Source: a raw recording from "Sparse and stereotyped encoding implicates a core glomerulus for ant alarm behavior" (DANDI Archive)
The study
The authors image odour-evoked calcium in the antennal lobe, the brain's first smell centre, of living clonal raider ants (Ooceraea biroi). They ask how alarm pheromones are represented across glomeruli and how alike this is between individuals. Ants received alarm pheromones, general odorants or paraffin oil (negative control).

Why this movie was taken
It is one of many trials, from the unilateral alarm pheromone set, not chosen for what it shows. A worker (97-104 days adult; ObirOrco-QF2, 15xQUAS-GCaMP6s, ie1-DsRed) received 48% 4-methyl-3-heptanol from 2.3 to 7.3 s. GCaMP6s in olfactory sensory neuron axons brightens as calcium rises. Right lobe, two-photon; up is lateral, right is anterior, but the picture may be rotated or mirrored. Left: fluorescence, dim planes brightened. Right: largest dF/F among planes against the first two volumes, black 0% or less to white +150%; falls are not shown. Maximum projection of 8 of 33 planes (35-140 µm deep, 15 µm apart), so depth is lost. 40 volumes, about 1.2 s apart, 0-47.18 s; 0.385 µm per pixel. Sideways shifts were corrected per plane; depth drift and bleaching were not. Movement or drift can cause speckle, patches or bright edges at right.

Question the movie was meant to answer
Does fluorescence in the antennal lobe change around the odour pulse, and if so where, when and for how long, as distinct from movement or drift?

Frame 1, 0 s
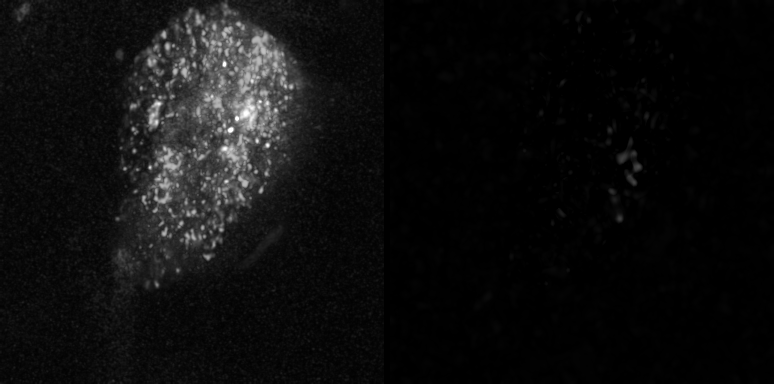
The olfactory sensory neurons of this ant send their axons from the antenna into the antennal lobe, where they end in glomeruli. In insects generally, neurons expressing the same receptor tend to converge on the same glomerulus, so an odour's identity becomes a spatial pattern of activity. Clonal raider ants have about 500 glomeruli, reflecting an expanded odorant receptor family. ObirOrco drives GCaMP6s in neurons carrying the shared co-receptor Orco, so the signal reports calcium in the sensory input, not in local or projection neurons. When odour opens receptor-Orco channels, spikes should travel to the terminals, admit calcium and brighten GCaMP6s. The trial asks which terminals 4-methyl-3-heptanol, an alarm pheromone, recruits and for how long.

The lobe is now at rest, 2.3 s before the pulse. Labelled axons fill an oval neuropil with uneven, punctate baseline fluorescence; the brightest points are probably dense terminals or reporter accumulations, and brightness alone does not show activity. A small mid-lobe cluster, toward the presumed anterior side, carries a weak dF/F signal. Because this volume is part of its own baseline, that means only that it was brighter now than in the next volume. It could be spontaneous input or slight tissue movement, but cannot be an odour response.

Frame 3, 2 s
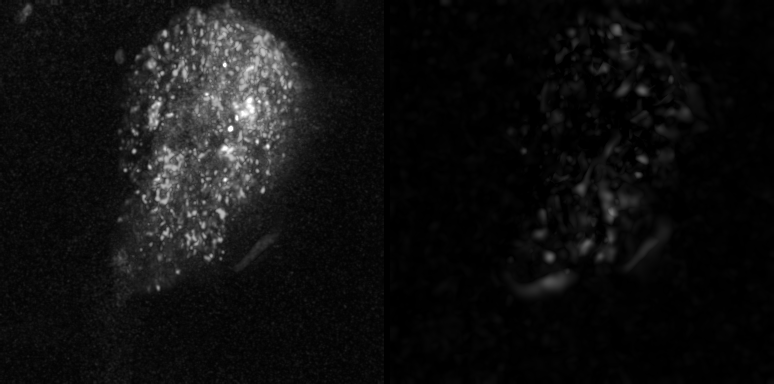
The tissue probably shifts in this volume, so the lobe's widespread weak dF/F cannot yet be read as odour-evoked input. At about 2.4 s, odour delivery has only just begun, leaving little time for odour to reach the antenna, drive spikes and brighten GCaMP6s. The signal is scattered rather than confined to a few glomeruli. It also forms an arc along the presumed medial border and a streak over a thin structure outside the neuropil, which also brightens in the raw fluorescence. Terminals responding through their receptors should not outline an edge, whereas a small displacement or change in depth would. The ant may have moved on its own or as airflow changed; a very early response mixed in cannot be excluded.

The weak mid-lobe cluster seen at rest has faded. Near the medial end, several spots that rose about a second earlier remain, so they began before odour and reflect spontaneous activity or movement.

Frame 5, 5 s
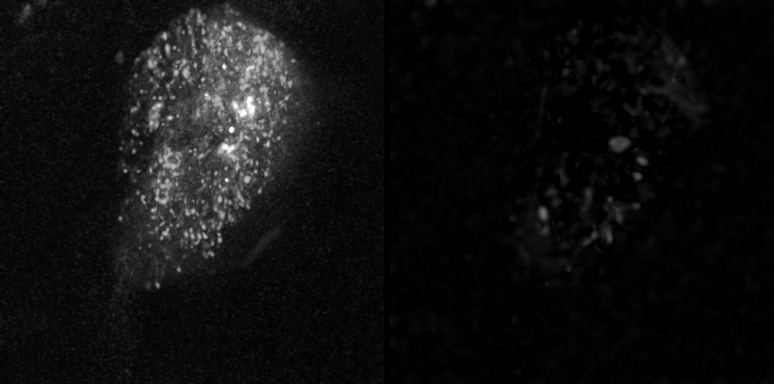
A single glomerulus in the middle of the lobe may now be responding to the alarm pheromone, about 2.5 s into the pulse. Its dF/F signal is a smooth, compact patch that was absent one volume earlier, and it is moderate in size. That is what converging axons of one receptor type would give if their terminals admitted calcium together, and the delay probably includes odour travel and GCaMP6s rise time. One volume cannot prove this, because a depth shift could bring a bright structure into a plane; persistence through the pulse would strengthen it.

Two smaller spots on its presumed anterior-medial side were already present at 2.4 s and barely change, so they are poor evidence for odour. A spot at the posterior edge strengthened by 4 s and persists, but uncertainly. The medial arc has gone and much of the scattered signal has weakened, supporting movement as its cause. Most terminals show no clear recruitment.

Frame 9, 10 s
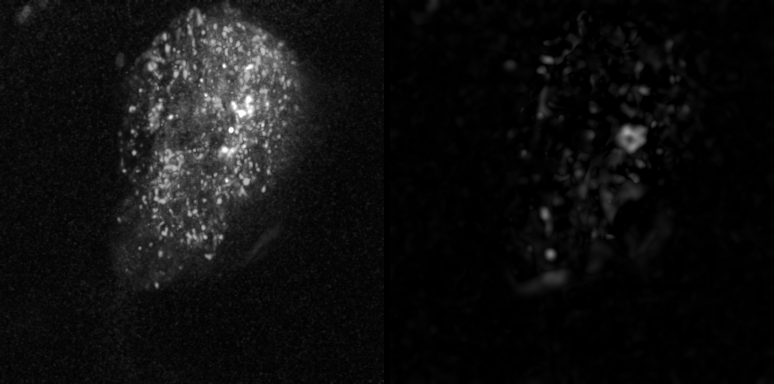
A localized calcium signal in the middle of the lobe is now the best candidate for an alarm-pheromone response. The compact patch persists through the pulse, barely changing at 6 s and gaining a brighter rim near odour offset. At about 8.5 s a stronger ring-shaped signal appears beside it, roughly half a width toward the presumed anterior-lateral side, while the first patch fades to a remnant. The ring brightens further by 9.7 s. So the earlier single-glomerulus reading may be too simple: two neighbouring glomeruli may be responding in sequence, or one seen at changing depth. In honeybees and flies, sensory axons end in a glomerulus's outer rind and spare its core [PMC3807565], which could explain the dim core if this ant's glomeruli are built alike. Lingering odour and slow GCaMP6s decay could carry the signal past offset.

The nearby small spots stay in place, arguing against simple sideways drift. Movement probably recurs at 7 and 10 s, when the medial edge and a spot just lateral to it brighten together as they did at 2.4 s. Both fade at 8 s, while the ring is strong, so the ring does not follow that movement. A depth shift remains possible.

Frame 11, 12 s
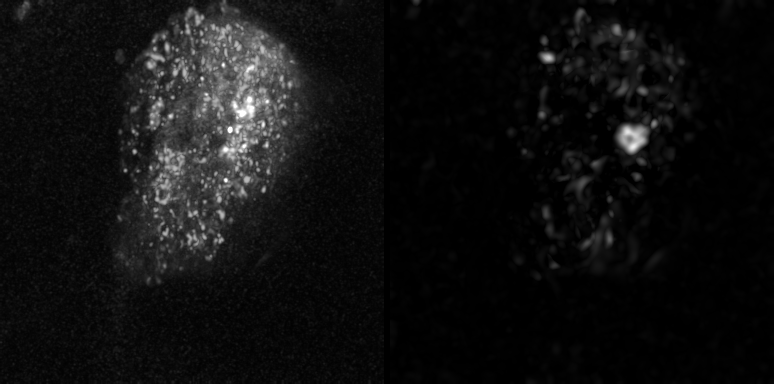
The ring-shaped candidate glomerulus keeps gaining calcium signal well after the alarm pheromone has stopped. Its dF/F rises at 11 s and again at 12 s, to about +100% across its width nearly 5 s past offset, and the rim fills out around a dimmer core while position and outline barely change. Slow GCaMP6s decay, suggested earlier, could prolong a signal but not keep raising it. Continued sensory firing is a better guess, perhaps because this concentrated odorant lingers in the airstream or on the antenna. In Drosophila, sensory axons can also give prolonged or off responses to some odours [PMC5960692]. Slow drift of the glomerulus into a sampled plane could also produce the climb.

Brief movement alone explains it poorly: the medial edge fades by 11 s, the streak outside the lobe brightens then weakens, and curved bands medial to the ring change shape each volume, yet the ring climbs steadily. The earlier neighbouring patch is no longer distinct, so two glomeruli remain unproven. A spot at the posterior-lateral edge, which had flickered weakly since about 4 s, brightens sharply in this volume; its earlier coming and going makes recruitment by odour uncertain.

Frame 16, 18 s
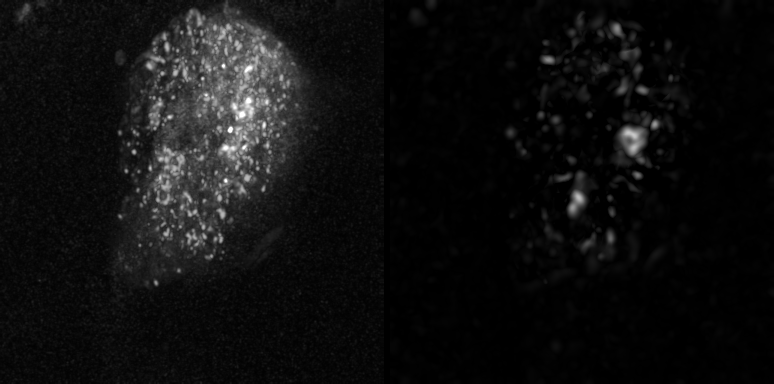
The candidate glomerulus has stopped climbing and now holds a raised calcium signal about 11 s after the alarm pheromone ended. Its dF/F drops at 13 s, stays lower at 15 s, nearly regains its 12 s level by 17 s and eases again at 18 s. The first dip coincides with more scattered signal elsewhere, so it probably includes movement rather than a pause in firing. GCaMP6s decay alone should be largely over, which leaves continued sensory input, perhaps from lingering odorant, or a lasting depth shift.

A second region, medial and posterior to it, emerges as a faint band at 13 s and condenses by 16 s into an elongated, two-lobed patch that persists. It could be another glomerulus recruited late, but it arises about 9 s after offset among the bands that kept changing shape, so drift is at least as likely.

The posterior-lateral spot stays bright until about 17 s and then fades to roughly half. Its cause remains unclear.

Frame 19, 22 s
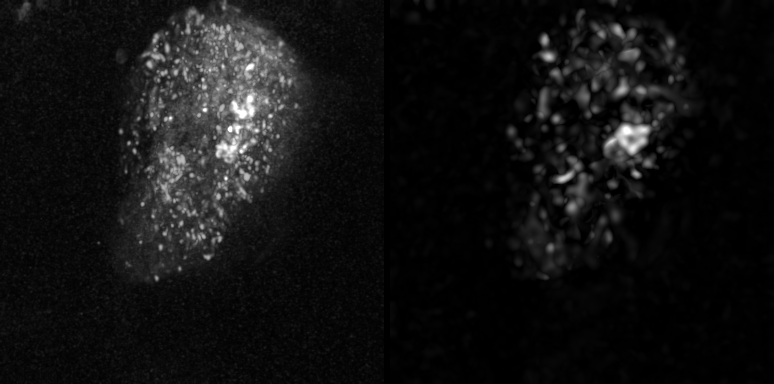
The candidate glomerulus probably still carries a real calcium rise about 14 s after the alarm pheromone stopped. At 19 s most scattered dF/F subsides while its signal holds, as expected if the tissue had returned near its baseline position but these terminals had not. That weakens a lasting depth shift, though hidden falls could make the lobe look calmer than it is. Its rim brightens and gains an anterior-lateral corner at 21 s, before widespread signal returns. This takes it back to about the level it had at 12 and 17 s, near +100% dF/F, so the simplest reading is a plateau of calcium sampled unevenly as the tissue moves, rather than a fresh burst of sensory firing.

At 22 s a second, dimmer rimmed outline appears on its posterior-medial side, near the earliest patch. Two outlines together favour neighbouring glomeruli, but movement probably exposed the second, since speckle spreads across the lobe and the outside streak disappears.

The late two-lobed patch has shrunk and weakened since 19 s, making sustained recruitment there less likely.

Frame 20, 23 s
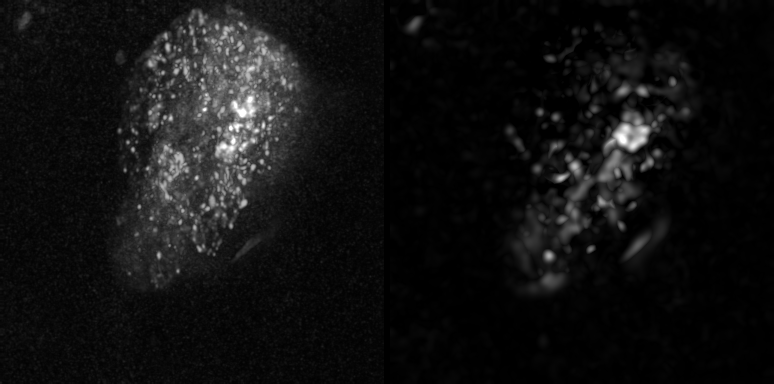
The candidate glomerulus keeps its raised calcium signal about 16 s after the alarm pheromone ended, even though the tissue around it has probably shifted again. Scattered dF/F in the lateral half of the lobe subsides, while the medial edge and the thin structure outside the lobe reappear, the latter in raw fluorescence too. Through this change the ring keeps its place, size and most of its strength, with only its brightest part moving around the rim toward the posterior-medial side. A signal that survives such different tissue positions is more likely to be calcium in these terminals than a structure passing through one plane, though slow depth drift could still contribute.

The second rimmed outline shrinks to a curved remnant as the speckle clears, so movement probably exposed it, and a second responding glomerulus is less well supported. Broad bands now run from the ring toward the medial-posterior lobe. They could be axon bundles, but they appear with the shift, so they are poor evidence for new recruitment.

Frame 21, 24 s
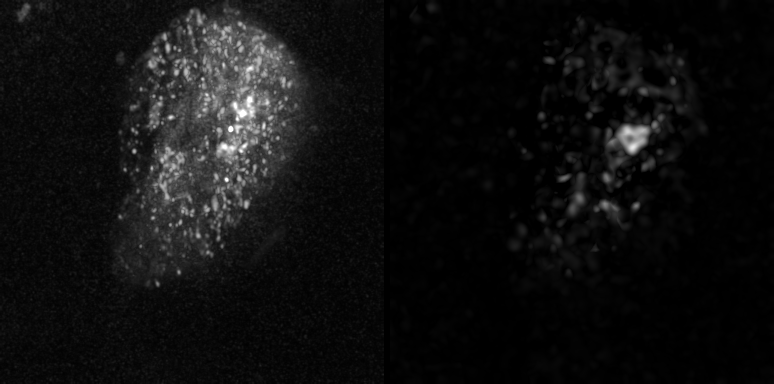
The candidate glomerulus still holds its raised calcium signal about 17 s after the alarm pheromone ended, while most of the signal around it falls away within one volume. The broad bands toward the medial-posterior lobe break up into a few small patches, the medial edge disappears, and the thin structure outside the lobe nearly vanishes in raw fluorescence too. Losing all of these together fits the tissue shifting again better than many axons falling silent at once, so it strengthens the view that the bands were not new recruitment.

The ring keeps its position and its dim core, but the small bump on its lateral side is gone and its outline is now nearly triangular. The terminals are probably being sampled at a slightly different depth, so the redistribution around the rim need not mean different axons are firing. The curved remnant beside it dims further, leaving little support for a second responding glomerulus.

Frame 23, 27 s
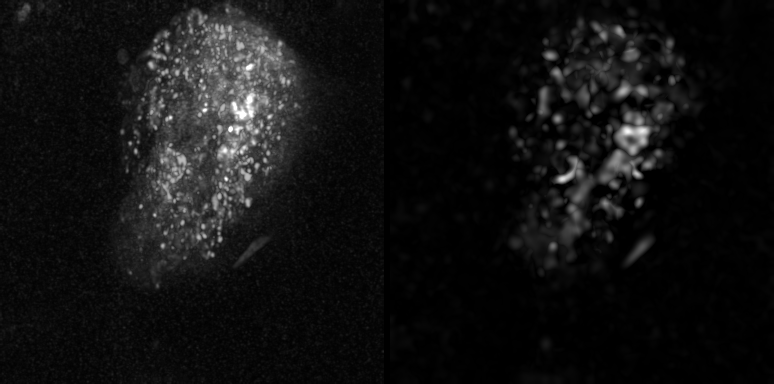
The candidate glomerulus still carries a raised calcium signal about 19 s after the alarm pheromone ended, through another probable tissue shift. It is only slightly weaker than at 24 s when the rest of the lobe is fairly quiet at 25 s. By 27 s speckle covers most of the lobe, and the thin structure outside it brightens in both raw fluorescence and dF/F. The ring stays in place, but its core darkens and its rim becomes less even, so its terminals are probably being sampled at a different depth. A slight fall in calcium could be hidden in that change.

The broad bands toward the medial-posterior lobe return together with the outside structure, much as at 23 s. This repeated pairing suggests that the tissue revisits a similar position, perhaps through the ant's own body movements, and argues against new sensory recruitment. A sharp crescent posterior to the bands brightens at the spot where a dimmer one lay at 13 s and again at 22-23 s. A structure that comes and goes in the same place with the speckle looks more like a displaced edge than a filled glomerulus.

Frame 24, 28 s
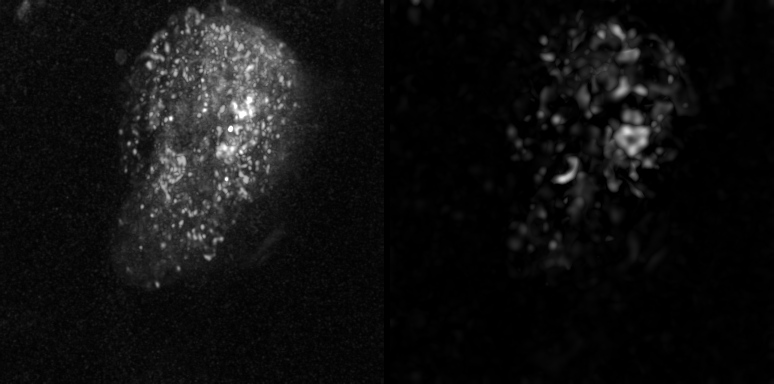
The candidate glomerulus still holds a raised calcium signal about 21 s after the alarm pheromone ended, though its rim is slightly dimmer than at 27 s. The ring keeps its place, near-triangular outline and dim core while the tissue probably shifts back. The broad bands next to it break up into a faint haze and small fragments, and the thin structure outside the lobe almost disappears in both raw fluorescence and dF/F. The bands and that structure have now come and gone together twice, which makes movement their most likely cause. The ring's peak was at 22-23 s and it has since lost about a quarter, which may be the start of a calcium decline, though shifts in this interval leave that uncertain.

The crescent posterior-medial to the ring persists almost unchanged, so it does not follow exactly the same movement as the bands. Because it also appeared at 13 s and 22-23 s in the same place and then faded, it is better read as a structure moving in and out of the sampled planes than as sensory terminals newly recruited by odour.

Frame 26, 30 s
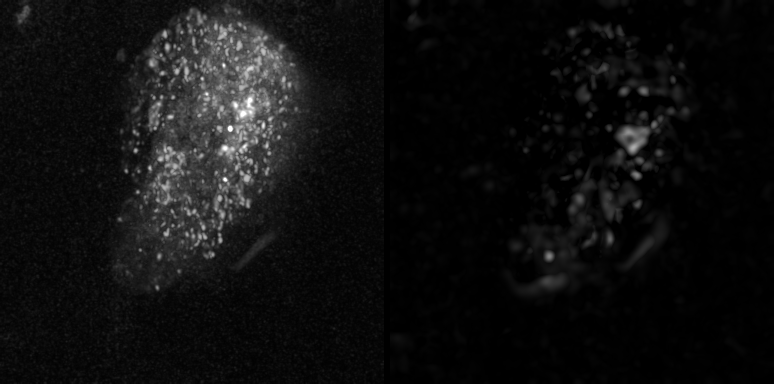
The candidate glomerulus remains the most stable calcium signal in the lobe, about 23 s after the alarm pheromone ended, but it is now clearly weaker. Its rim holds through 29 s, then dims and smooths by 30 s, keeping its place and near-triangular outline. The tissue probably shifts in that same volume: speckle in the lateral lobe falls, while the medial edge and the thin structure outside the lobe reappear, the latter in raw fluorescence too. At 23 s the same landmarks were visible and the ring was near its strongest; now, in a similar tissue position, it has lost about two fifths of that signal. Falling calcium in its terminals is therefore the likelier reason, although a different sampling depth could still contribute.

The crescent posterior-medial to the ring shrinks at 29 s and is almost gone at 30 s, as it did after its earlier appearances. It gives little support for sustained recruitment. Faint patches medial to the ring already appear at 29 s without the outside structure, so their pairing is looser than I suggested.

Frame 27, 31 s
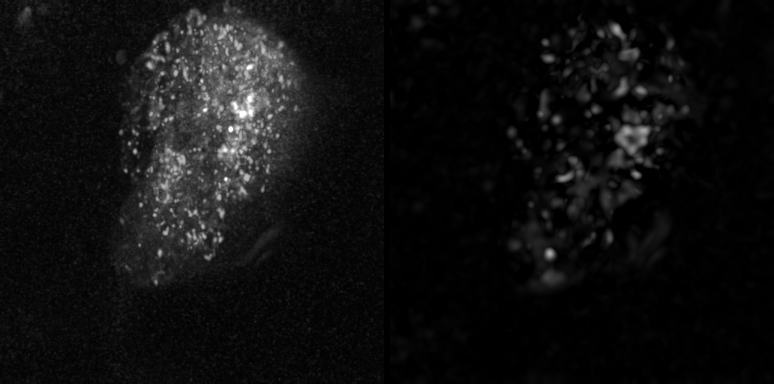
The candidate glomerulus still holds a raised calcium signal about 24 s after the alarm pheromone ended, only slightly below its level at 30 s. Its rim is now brightest at its lateral corners instead of its medial tip, around a wider dim core. The tissue probably shifts again in this volume: speckle spreads through the lateral and posterior lobe, the medial edge shrinks, and the thin structure outside the lobe blurs and fades in raw fluorescence too. A slightly different depth through the same terminals would explain the changed rim. It would not easily explain the lower level, because the medial edge and the bright spot beside it are still in view as at 23 s, when the ring was almost twice as strong. A slow fall in calcium remains the better account.

Faint patches border the ring on its lateral and posterior-medial sides. Because they strengthen with the shift, they are weak evidence for neighbouring glomeruli being recruited. The crescent posterior-medial to the ring brightens again where it had nearly vanished; such flickering suits tissue moving through focus better than sustained sensory input.

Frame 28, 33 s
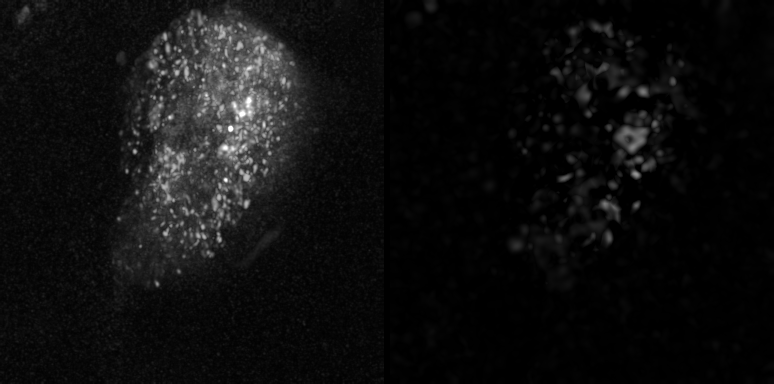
The candidate glomerulus still carries a raised calcium signal about 25 s after the alarm pheromone ended, but at roughly half of its 22-23 s level. Its rim is slightly dimmer than at 31 s and more even, and its dim core has narrowed, with position and outline kept. The narrower core suggests that the same terminals are again being sampled at a slightly different depth. The lower level looks like calcium falling, since the lobe is about as quiet as at 19 and 25 s, when the ring was markedly stronger.

The tissue has probably moved again: speckle falls in the lateral and posterior lobe, the bright spot near the medial end is lost, and the structure outside the lobe sharpens in raw fluorescence yet leaves almost no dF/F. This quiet need not mean a return to the starting position, because falls are hidden.

The bands medial to the ring mostly fade, leaving a brighter, irregular patch within them. Such a late, single-volume patch is poor evidence for another recruited glomerulus. The crescent persists, but dimmer.

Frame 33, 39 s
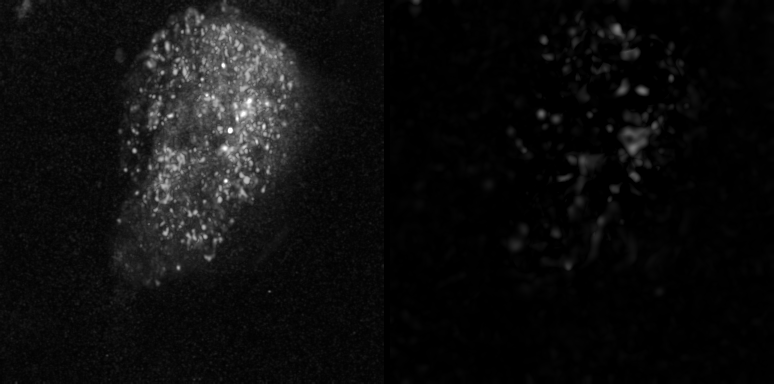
The candidate glomerulus is losing its calcium signal about 32 s after the alarm pheromone ended. Its dF/F falls by about a third between 33 and 34 s, partly recovers at 35 s, and then stays near +35% from 36 to 39 s, about a third of its strongest level. Its core fills in at 38 s and is partly open again at 39 s. The short swings accompany changes elsewhere in the lobe, so they suit changing sampling depth. The downward trend runs through both quiet and speckled volumes and is better explained by sensory input dying away. So slow a fall is hard to attribute to GCaMP6s decay alone; prolonged input and a contribution from depth drift both remain possible.

Curved bands run from the ring toward the medial-posterior lobe at 34-36 s, again with the outside structure, supporting shared movement. At 38 s the tissue probably shifts strongly: many spots brighten together, and the medial edge and the spot beside it return for that volume, as they have repeatedly since 2.4 s. By 39 s the outside structure is almost gone, yet a differently placed patch and band remain posterior-medial to the ring, so that pairing is incomplete. None shows sustained recruitment.

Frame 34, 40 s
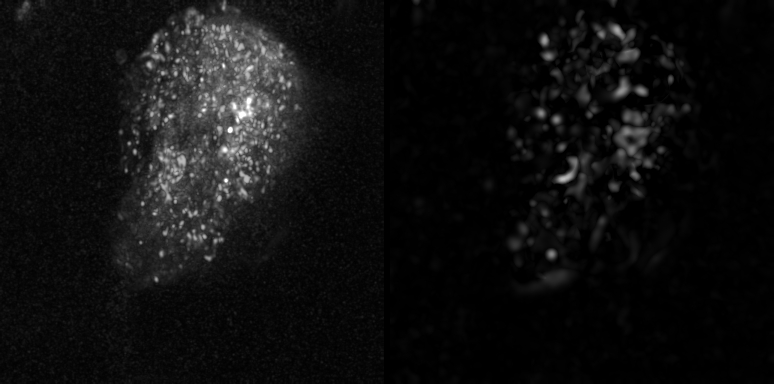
The candidate glomerulus still carries a calcium signal about 33 s after the alarm pheromone ended, but a modest one, near two fifths of its strongest level, and the tissue around it has probably shifted again. Its rim keeps similar strength and position to the last volume, while its dim core opens further, so these terminals are probably being sampled at a slightly different depth.

Many spots across the lateral and posterior lobe brighten together, and the medial edge and the spot beside it return. This edge has now come and gone many times since 2.4 s, so the tissue keeps revisiting a similar position, probably through the ant's own movements and regardless of odour.

The brightest signal is now a sharp crescent posterior-medial to the ring, in the same place as those at 22-23 s and 27-28 s. A patch bordering the ring laterally also strengthens. Because both rise with the general brightening, they are weak evidence for new sensory recruitment. Calcium in the ring has evidently declined, although slow depth drift may add to the loss.

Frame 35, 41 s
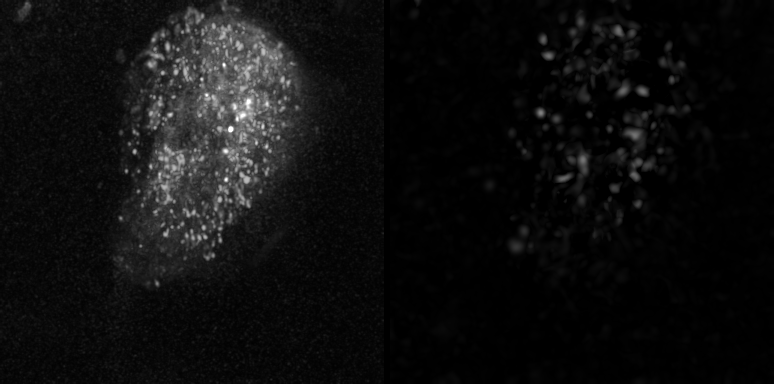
The candidate glomerulus loses its ring-shaped signal for the first time, about 34 s after the alarm pheromone ended. Only a compact patch remains on its lateral side, while the medial rim almost disappears and the patch bordering it laterally dims. The loss within one volume is uneven. Terminals sharing one receptor would be expected to lose calcium more evenly, so the tissue has probably moved to a different depth here. But the ring had already been fading since 22-23 s, to well under half, so this break-up falls on a signal that was nearly spent.

Other signals fall in the same volume: the crescent posterior-medial to the ring splits into dimmer fragments, and the medial edge vanishes. Several small lateral spots keep their places, which argues against a large sideways shift.

The strong ring survived many such shifts between 12 and 29 s, whereas the weak one does not. That pattern fits falling calcium made patchy by movement better than a glomerulus that merely drifted out of view, though drift cannot be excluded.

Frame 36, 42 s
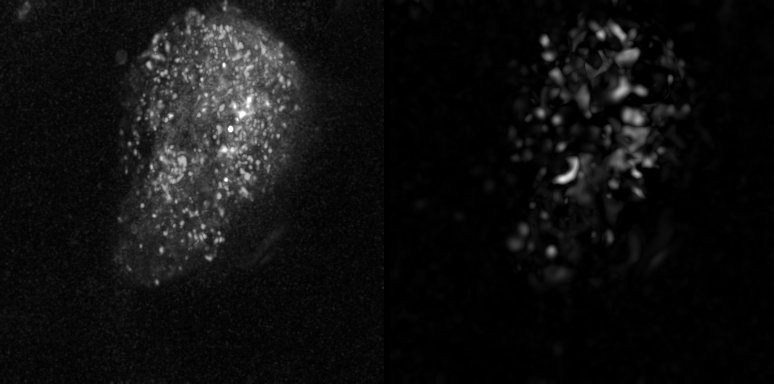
The candidate glomerulus regains its near-triangular ring and dim core about 35 s after the alarm pheromone ended, just one volume after breaking up. Such a quick, reversible loss suits the tissue moving through focus better than terminals losing and regaining calcium, so the disappearance at 41 s was not simply the end of a response. The ring is now a modest signal, dimmer than the paired patch bordering it laterally.

Its return does not prove persistent calcium. The lateral patch, many lateral spots and haze medial to the ring brighten in the same volume, and the thin structure outside the lobe sharpens in raw fluorescence. The crescent's fragments also give way to a sharp, bright arc, lying against a curled structure in the raw fluorescence, which favours a displaced edge over new sensory recruitment. The ring survived the quiet volumes at 19 and 25 s but not at 41 s, so calcium may have declined by now, leaving its late signal more dependent on depth.

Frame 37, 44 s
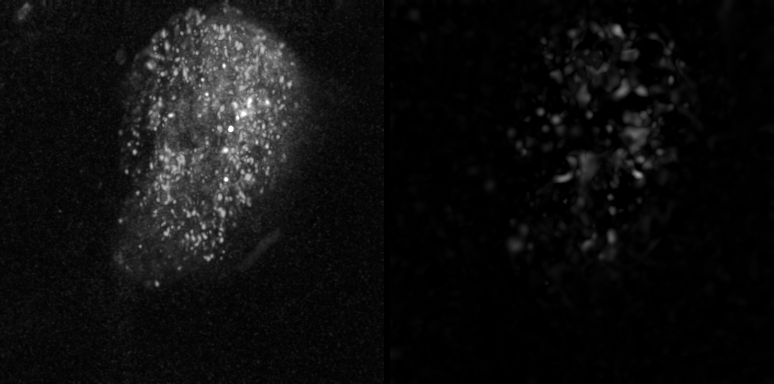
The candidate glomerulus keeps only a dim, near-triangular patch about 36 s after the alarm pheromone ended. Its signal falls by about a quarter from 42 s and its dim core is no longer distinct, while many stronger signals around it fall further. The paired patch bordering it laterally and several lateral spots lose much of their dF/F within this volume but keep their places, so the tissue has probably changed depth rather than slid sideways. What remains at the glomerulus is near its level at 41 s, less than a third of its strongest. Some residual calcium could explain this, but so could depth, and this volume does not settle it.

The sharp arc posterior-medial to the ring shrinks to a short streak just as the curled structure beside it becomes faint in the raw fluorescence. That strengthens the displaced-edge reading. A diffuse patch strengthens between the arc and the ring, within the area that carried the shifting bands. So long after odour, and during a shift, it is poor evidence for newly recruited axons.

